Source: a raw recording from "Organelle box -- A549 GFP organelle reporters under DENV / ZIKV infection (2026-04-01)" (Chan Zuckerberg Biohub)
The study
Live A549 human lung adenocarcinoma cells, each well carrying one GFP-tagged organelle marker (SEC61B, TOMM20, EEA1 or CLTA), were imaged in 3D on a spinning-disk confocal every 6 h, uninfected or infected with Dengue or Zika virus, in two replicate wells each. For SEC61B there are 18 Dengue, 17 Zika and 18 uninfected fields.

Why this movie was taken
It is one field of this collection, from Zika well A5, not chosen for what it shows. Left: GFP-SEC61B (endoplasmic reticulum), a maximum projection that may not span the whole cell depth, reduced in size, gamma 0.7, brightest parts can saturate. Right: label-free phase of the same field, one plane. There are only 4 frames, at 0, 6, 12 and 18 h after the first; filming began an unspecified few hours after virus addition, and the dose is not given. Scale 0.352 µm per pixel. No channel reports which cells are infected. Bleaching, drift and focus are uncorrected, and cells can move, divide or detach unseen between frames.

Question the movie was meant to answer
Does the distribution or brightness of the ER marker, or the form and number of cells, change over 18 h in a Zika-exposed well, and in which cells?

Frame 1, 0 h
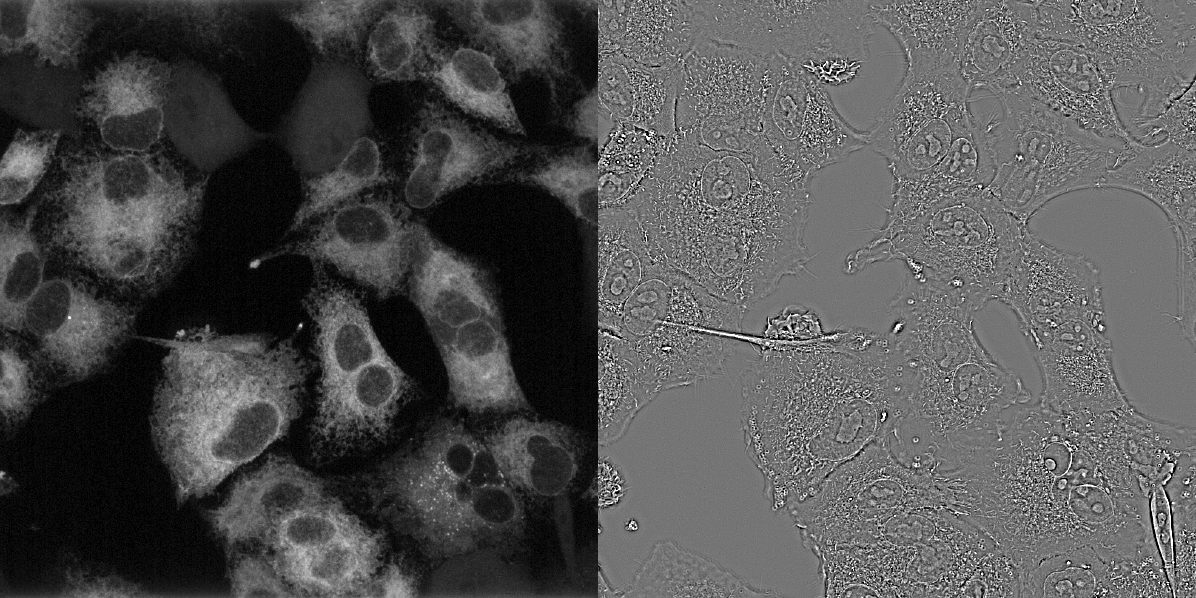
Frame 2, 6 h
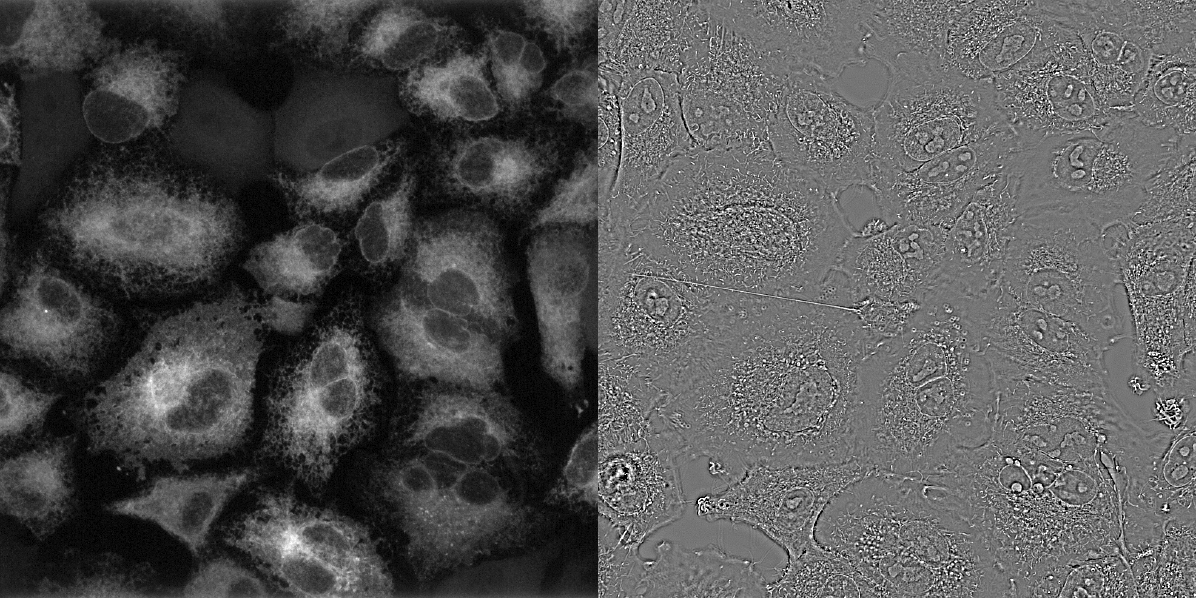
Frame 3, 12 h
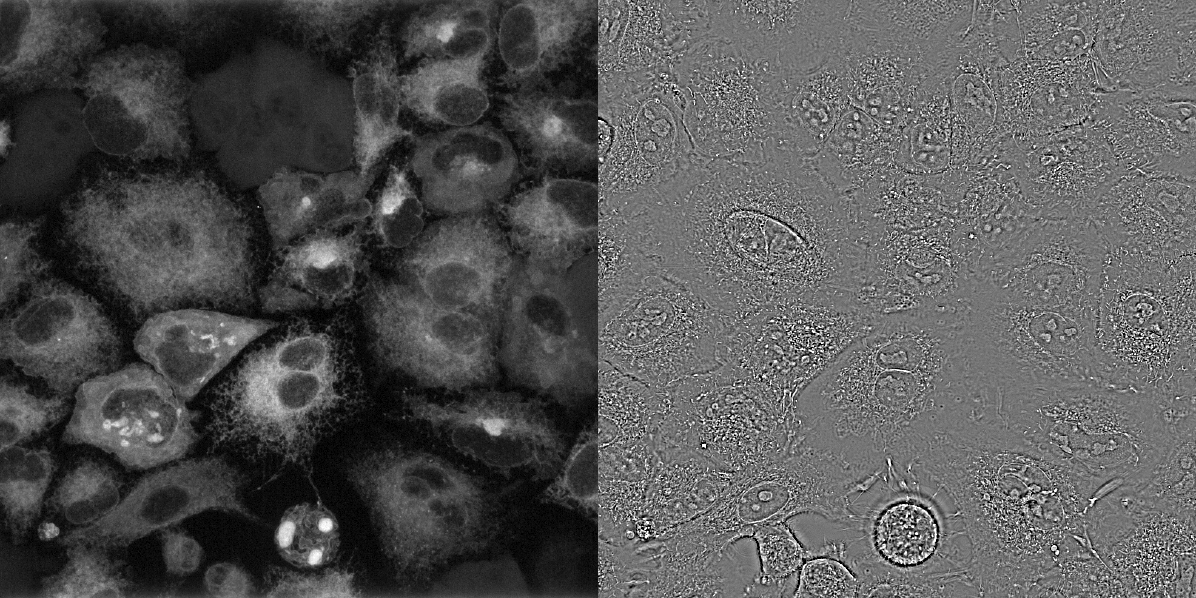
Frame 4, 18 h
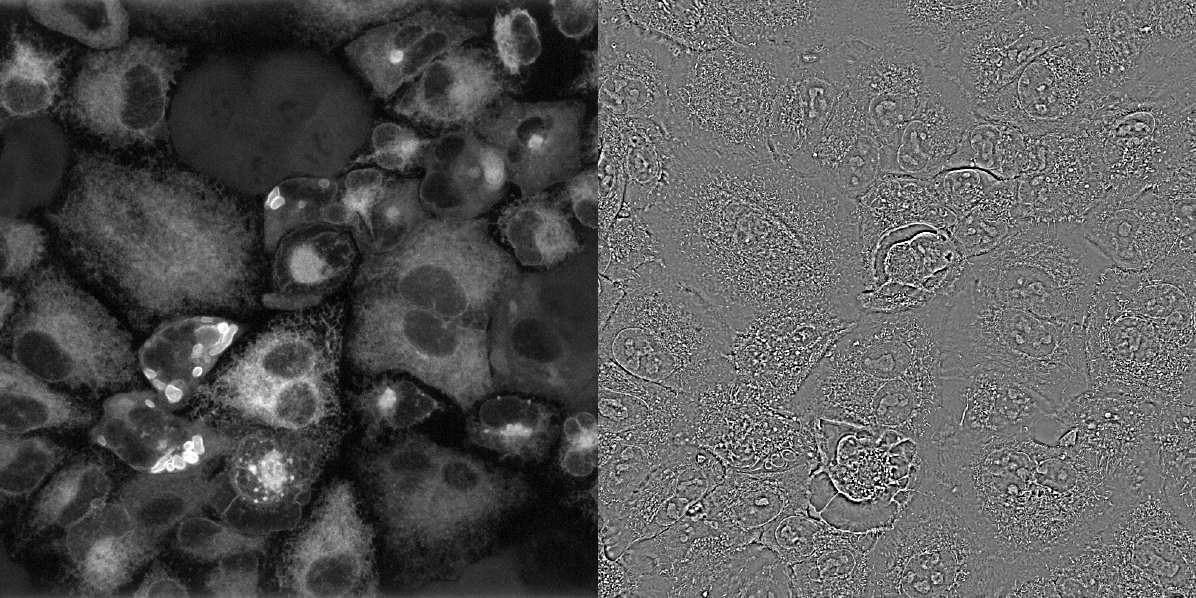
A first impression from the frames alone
SEC61B clumps beside or over the nucleus are replaced by bright-walled bodies at the cell edge. At 12 h the clumps are irregular and lie mostly over or beside the nuclear area, most clearly in the lower cell. At 18 h the bright material forms discrete rounded bodies, many brighter at the wall than inside, crowded along one edge of each cell with a few elsewhere on the rim. This goes beyond condensation: membrane seems to have changed both form and place. The known Zika arrangement is juxtanuclear (established knowledge), so edge bodies need another explanation. Clumps may have matured into whorls or swollen cisternae and been pushed outward as the interior emptied, or old clumps may have dissolved while new bodies formed at the edge (inference). A third cell below the faint group reaches a similar state.

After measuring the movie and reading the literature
Zika-exposed cells form bright-rimmed ER bodies at edges
In six Zika-exposed lung cells from three fields, the ER marker formed micrometre-sized bright-rimmed bodies near the cell edge by the last frame, and in four of them a fainter clump stayed in the middle, so the bodies may have formed at the edge rather than moved there.

Three tests that would decide this could not be run: following single clumps between frames, z sections to show hollow shells, and an infection label. What follows is limited by that.

Seen: two touching Zika-well cells, possibly daughters of one large cell, have a smooth ER haze with irregular clumps beside or over the dark nuclear area at 12 h. At 18 h both hold sharply bounded oval SEC61B bodies, most near the margin. A third cell in the field does too, as do one and two cells in the two fields from the second Zika well: 6 clear cells in 3 of 3 Zika fields, a minority of cells. None was seen in one Dengue and two uninfected fields. That count is by eye and unblinded; an automatic ring finder failed on visible cases.

The marker becomes concentrated: bright pixels rise from 11-15% to about 60% of displayed GFP in the two cells, without a rise in total. The cut-off loosened as medians fell, and the reticular cell at 6 h scored 46%, so the size of the rise is uncertain. The edge shift is clear in the lower cell (11.5 to 4.4 µm) and weak in the upper; neither final mean differs from that of all cell pixels. The cells also shrank.

Rims appear in clean unsaturated bodies (centre 0.69-0.86 of the median wall), but not in every direction, and one 12 h clump gave 0.75. Three solid masses lack a clear rim. Phase outlines the edge group in the lower cell only. Maximum projection cannot create bodies, but it can fill a shell and can place clumps above or below the nucleus over it; saturation hides some interiors.

Inference: a fading central clump persists in 4 of 6 cells, and in the third cell the bodies lie about 10 µm from it. This favours new formation at the edge, about 50%. Against it, the upper cell's clumps already lay where its bodies appear, and the lower cell's clumps mostly vanished.

Cause and identity are untested. The nearest paper opened shows oval GFP-Sec61β whorl rings up to 5 µm under drug-induced ER stress; swollen ER vacuoles of Zika paraptosis-like death fit as well. Live Zika imaging described inward convergence instead. What is left as new is the marginal position in Zika-exposed A549 cells, but the key vacuolization paper could not be opened and no source paper exists. I score it as a new case of a known kind.

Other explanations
Route. 1. Clumps moved outward: about 20%; fits the lower cell, not the persisting clumps in 4 of 6. 2. Growth in place, or clumps already peripheral and only projected over the nucleus: about 30%; fits the upper cell; not testable without z.
Identity. 3. Whorl/OSER-like stacks: about 40%; fits bright walls, size and marker. GFP tags can cause such stacks without virus; rimmed edge bodies were absent from 2 uninfected fields, a small sample. 4. Swollen ER cisternae or vacuoles of Zika paraptosis-like death: about 40%; fits rims and smooth centres in phase in one cell. Bright interiors do not exclude it, since projection fills a shell. 5. General dying-cell ER collapse: about 20%; cells had shrunk.
Display or sharpening artefact: under 5%, as three solid masses shown the same way have no clear rim and phase shows the lower cell's bodies.
Smooth cells with dark centres also occur in uninfected and Dengue fields, some probably mitotic, so the 12 h texture is not Zika-specific.

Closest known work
Nearest, PMC8026990 (opened, passages read): thapsigargin turns ER into oval rings up to 5 µm, about 3 per NRK cell, shown as whorls by EM and marked by GFP-Sec61β. Same: marker, ring form, size range. Left as new: appearance in Zika-exposed A549 cells, near the margin, with central clumps fading.
PMC10754076 (opened, passages): live SIM of Zika-infected cells; ER clusters merge and move inwards, concentrating about 50% of ER. Differs: opposite direction; no rimmed edge bodies in the passages read.
PMC7708840 (opened, passages): Sec61β-GFP in fixed Zika-infected U87 cells; dense central crescent.
PMC6971992 (opened review, passages): cites Monel 2017 for ER-derived vacuoles and paraptosis-like death. Monel (PMC5470047) could not be opened, so it may already show this.
PMC7508361 (opened, passages): Zika vacuolization in myoblasts by EM at 48 h.
PMC13288479 (opened, abstract and passages): Zika replication vesicles cluster at the MTOC in A549 cells.
PMC9640912 (opened, passages): live ER reporter in Dengue infection; no rimmed edge bodies in passages read.

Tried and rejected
Automatic ring detector: found none in the main movie at 18 h, where they are plainly visible, and gave two small hits in an uninfected field; discarded, so specificity rests on unblinded viewing. Automatic hollow test merged neighbours and gave scattered values; not used. Many hand-placed centres in a check missed bodies or fell on walls or saturated pixels; only well-centred ones are quoted. Distance-to-edge mean does not show edge enrichment against the all-pixel mean. Bright-pixel fraction scored 46% in the reticular cell at 6 h. Mother total at 6 h (4436) is near the two cells' sum at 12 h (3976), consistent with division but no proof. ZIKV1_3 has no GFP, so it could not replicate well A5.

